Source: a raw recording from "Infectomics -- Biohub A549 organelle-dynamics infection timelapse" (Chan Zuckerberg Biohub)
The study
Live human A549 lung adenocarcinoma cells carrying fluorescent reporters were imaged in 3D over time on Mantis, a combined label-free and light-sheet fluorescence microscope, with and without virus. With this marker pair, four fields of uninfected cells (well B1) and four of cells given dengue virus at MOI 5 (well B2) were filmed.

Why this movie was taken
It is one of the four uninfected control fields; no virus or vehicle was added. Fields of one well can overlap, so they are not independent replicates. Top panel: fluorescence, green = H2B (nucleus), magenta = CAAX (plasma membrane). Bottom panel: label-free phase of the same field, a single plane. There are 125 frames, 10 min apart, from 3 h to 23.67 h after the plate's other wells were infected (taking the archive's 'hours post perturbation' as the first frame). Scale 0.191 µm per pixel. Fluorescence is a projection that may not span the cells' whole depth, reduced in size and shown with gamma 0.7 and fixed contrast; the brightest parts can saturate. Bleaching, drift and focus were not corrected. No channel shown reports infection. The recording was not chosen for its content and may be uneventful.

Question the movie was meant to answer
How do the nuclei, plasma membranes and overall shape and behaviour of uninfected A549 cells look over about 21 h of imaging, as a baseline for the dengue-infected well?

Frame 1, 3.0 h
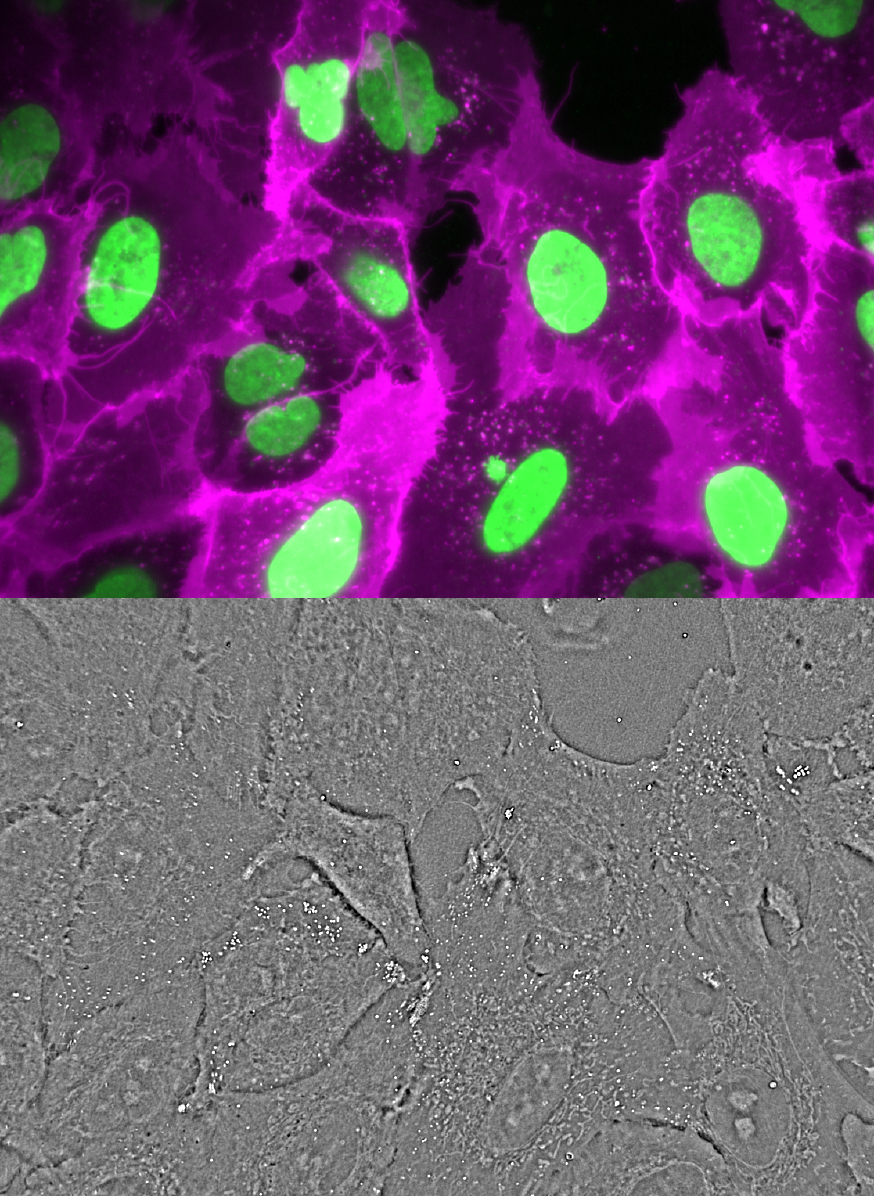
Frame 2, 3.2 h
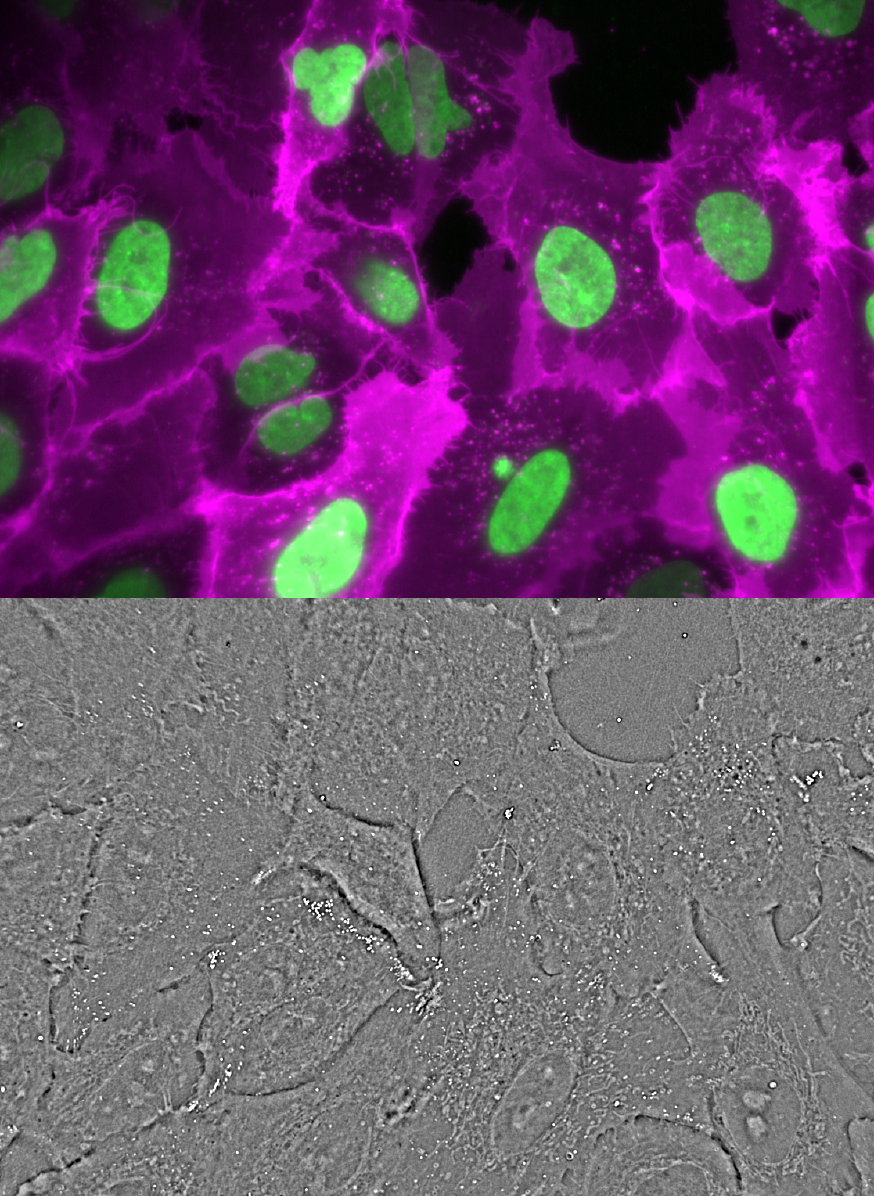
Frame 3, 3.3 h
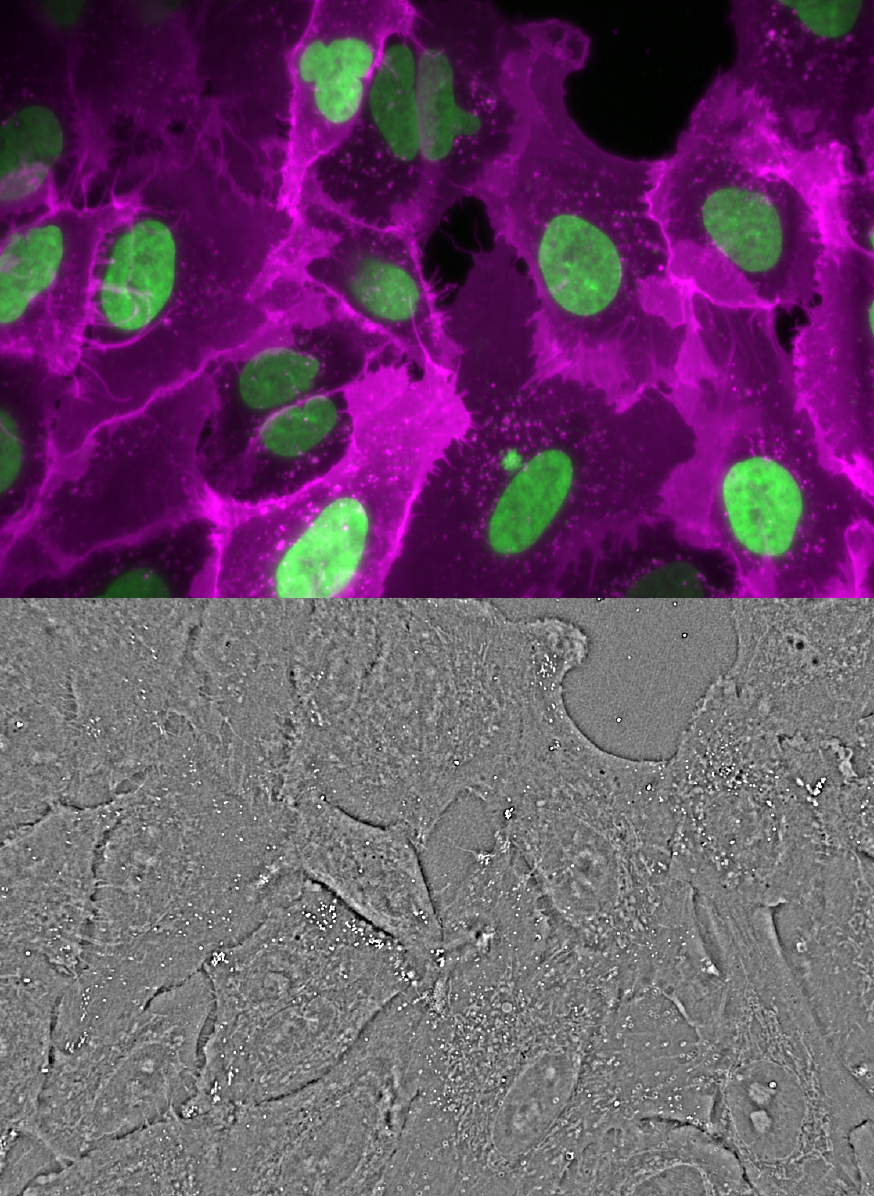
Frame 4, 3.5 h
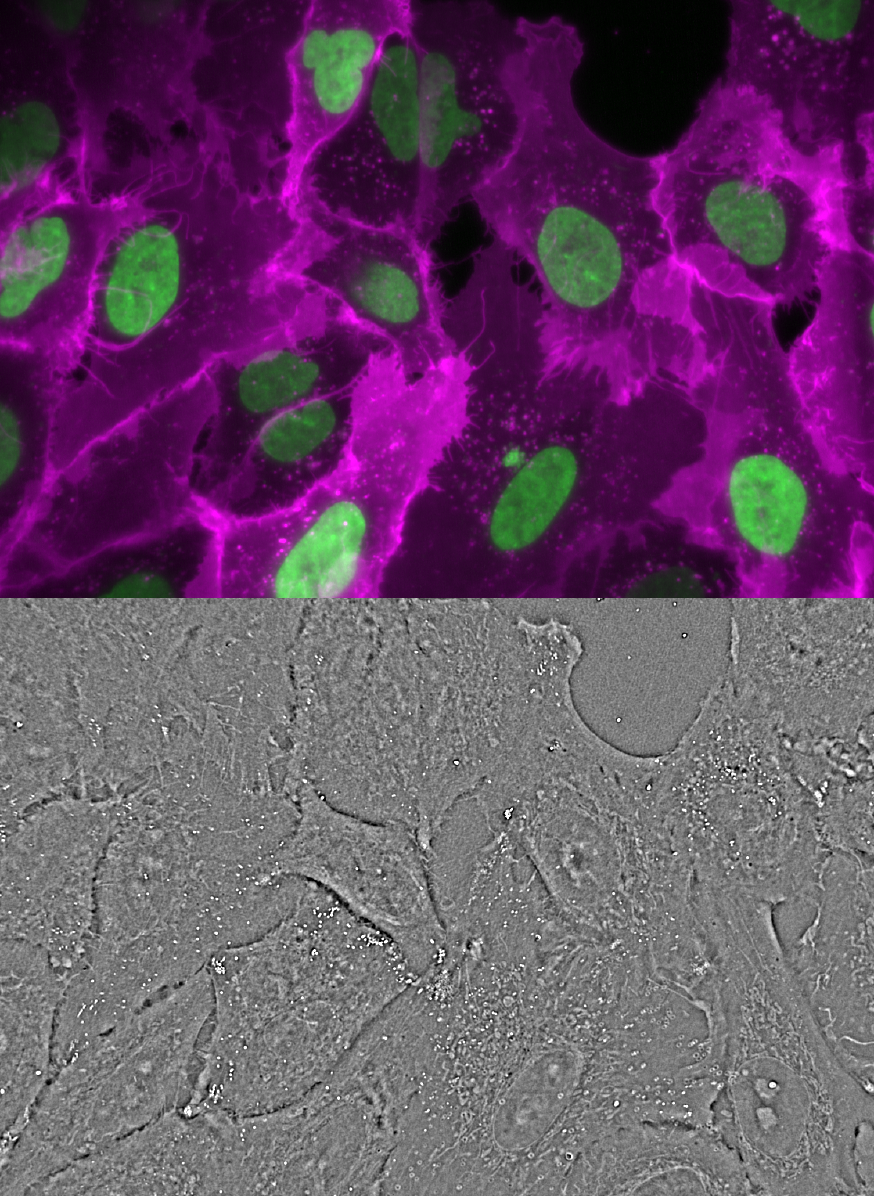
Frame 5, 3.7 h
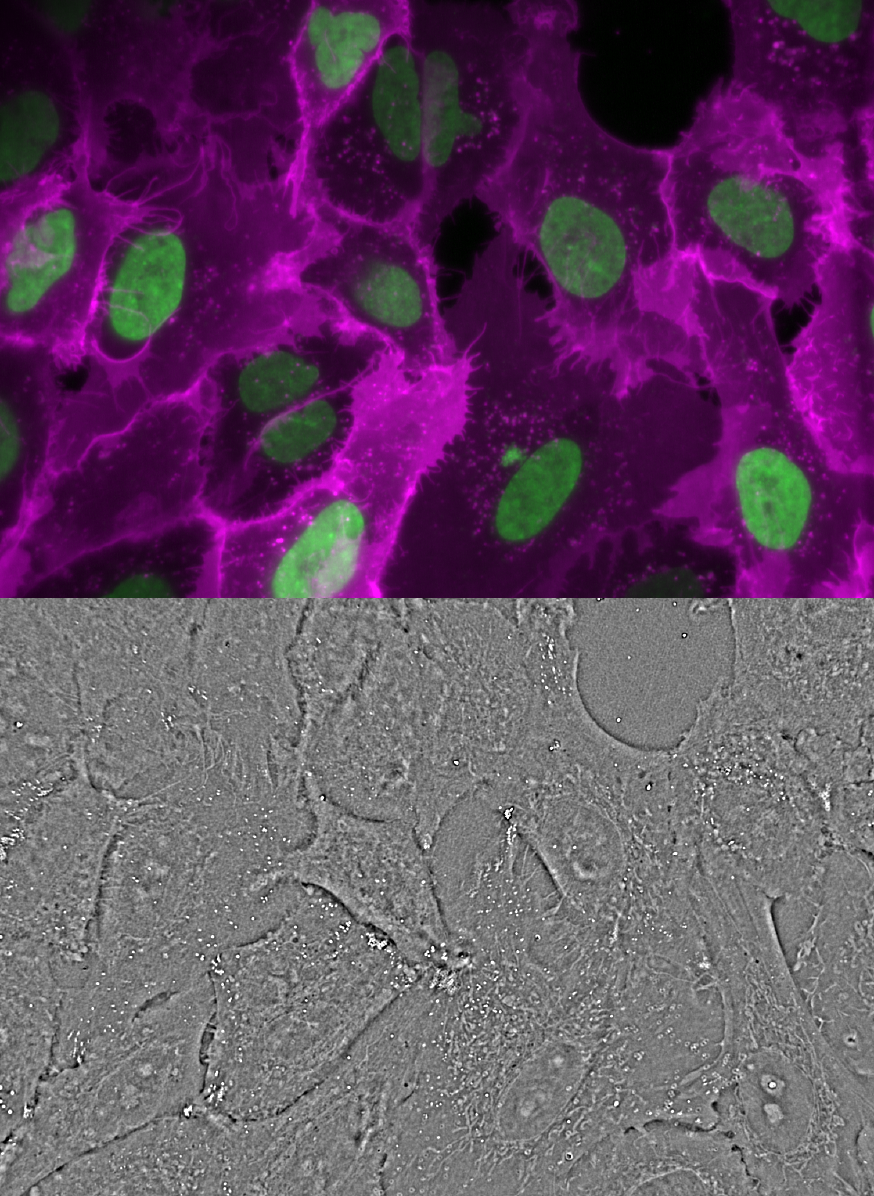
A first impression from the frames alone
Time in the field, rather than clock time, may set when a cell contracts: a natural dose series. Seen: resident cells bead and contract from about 6-13 h onward. Cells entering from the left arrive with brighter H2B and CAAX, dim after entry and mostly stay flat for many hours. Inference: cumulative light exposure may drive contraction, and staggered entry gives each cell its own exposure history. Location, crowding, expression and focus vary with entry as well, so the cause is not established. This decides whether the field is a valid uninfected baseline.

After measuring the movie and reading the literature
Newly arrived cells stay flatter than long-filmed cells
In a movie of uninfected human lung cells, most cells filmed from the start shrank while cells that wandered in later stayed flat, and pooled control fields lean the same way, but whether repeated imaging light, position at the edge or the fitness of wandering cells explains it cannot be told from these movies.

The decisive tests, unimaged neighbouring areas or a changed light dose, do not exist in this dataset, and two tests that could be run did not support time in view as the driver. Hours in view no longer predict contraction once speed and edge distance are included, and do not predict it among entrants alone. Cause therefore stays open.

What is seen is clear in the main movie. At about 16.5 h, 6 of 7 cells present from the start had beaded, narrowed or rounded, against 0 of 8 cells that entered later, scored by eye with origin hidden. Residents also contract in the other three control fields and in both dengue fields opened, so contraction here is not by itself evidence of infection.

Across the four control fields, 22 of 30 residents and 6 of 22 entrants were contracted. The main movie carries much of this: without it, 16 of 23 against 6 of 14, p=0.17, and in 001001 the proportions are 6 of 11 and 4 of 6. An automatic phase-texture score still separates the groups without the main movie (41.3 vs 35.0, p=0.0025). The dengue fields show no clear difference, on 2-3 entrant events.

Does time in view matter rather than clock time? A joint regression credits both equally. Comparing only still-flat cells, entrants have 0.21-0.38 of the residents' hazard; with speed and edge distance, 0.32-0.68, and two of three intervals include no effect. At equal time in view, entrants score higher for the first eight hours, contrary to a pure time-in-view rule; the groups match only at 8-11 h (36.4 vs 35.9, 12 entrants).

Light is plausible: nuclear signal fell to 13% in two hours. But entrants arrive at a median 7% of residents' first-frame brightness, so light may spill beyond the frame, or nuclei at the edge are clipped. Hours in view are not a measured dose.

The result does not depend on the fluorescence projection for contraction, since phase is one plane; focus could affect texture, but background texture falls. Bleaching ends some nuclear tracks early, and six of 38 entrants may be re-detections, whose removal changes little.

The nearest paper I opened is PC3 motility under blue light, which follows intensity rather than dose (PMC8718804); yeast growth follows cumulative dose (PMC7718758). Light-induced rounding and blebbing are known. Only the entry-based comparison was not found in print. One well, four fields: treat them as a baseline that changes during imaging, cause unknown.

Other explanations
1. Edge position or crowding, about 0.5 as contributor. For: edge distance itself raises hazard 3-fold per 100 px at threshold 36 (CI excludes 1) and weakens the entrant effect; near x-edges residents bleach less (0.415 H2B kept over frames 5-13, n=15, vs 0.316 inside, n=50), so edge position may also mean less light. Against: residents 35-140 px from an edge still score above entrants there, 41.0 vs 33.6, p=0.002 in frames 71-90, though p=0.12 and 0.06 in the first and last bins.
2. Selection of fit, motile, spread cells, about 0.5 as contributor. For: entry requires motility. Against: still-flat risk sets and a speed covariate leave the crude entrant ratio at 0.23-0.40, but fitness itself is unmeasured.
3. Absolute time (medium, temperature, gas), about 0.6 as co-cause: clock coefficient equals time in field. Does not alone predict the entrant difference.
4. Focus, projection, tracking artefact, about 0.07 as sole cause: the finding rests on the single-plane phase, not the fluorescence projection; out-of-plane rounding changes phase texture and bleaching shortens tracks (possibly informative loss). Against: lowest-percentile phase SD falls 11 to 6 while p90 rises and the main movie is clear by eye. 
5. Infection or contamination, 0.02: uninfected well, would not depend on entry.

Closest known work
Nearest: PMC8718804 (passages opened): time-lapse of a motile human cancer line (PC3) under graded blue light; motility follows intensity, not total dose. Same concern; differs in controlled light, motility readout, no entry-based comparison, and it speaks against a simple dose rule. PMC7718758 (passages opened): yeast growth follows cumulative dose. PMC12738901 PhotoFiTT (passages opened): controlled exposure, mitotic delay and stress-induced rounding in label-free images. PMC11567556 (passages opened): intestinal organoids; lists blebbing, motility change and death as known signs of phototoxicity. What is left as new: only the use of staggered entry into view as an internal comparison; not found in the abstracts searched or passages read, and not validated here.

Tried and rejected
Background/focus drift: background phase SD falls. Seam in 001000: straight borders are real cell edges. Duplicate cells between control fields: no peak above noise at frame 1, 60 px positive control gave 1.0. Re-detected residents as the source: excluding 6 of 38 leaves hazard ratios 0.40, 0.16, 0.28. Pure clock or pure time-in-field model: neither suffices. H2B brightness as predictor in residents: rho 0.26, p=0.08; CAAX rho 0.35, p=0.02, uncorrected. Arrival brightness as proof of no earlier exposure: rejected. Strict entrants only: by eye 3/12 contracted vs 22/30 residents, p=0.006; Cox same direction on 4-8 events, CIs including 1 once edge is added at three of four thresholds.

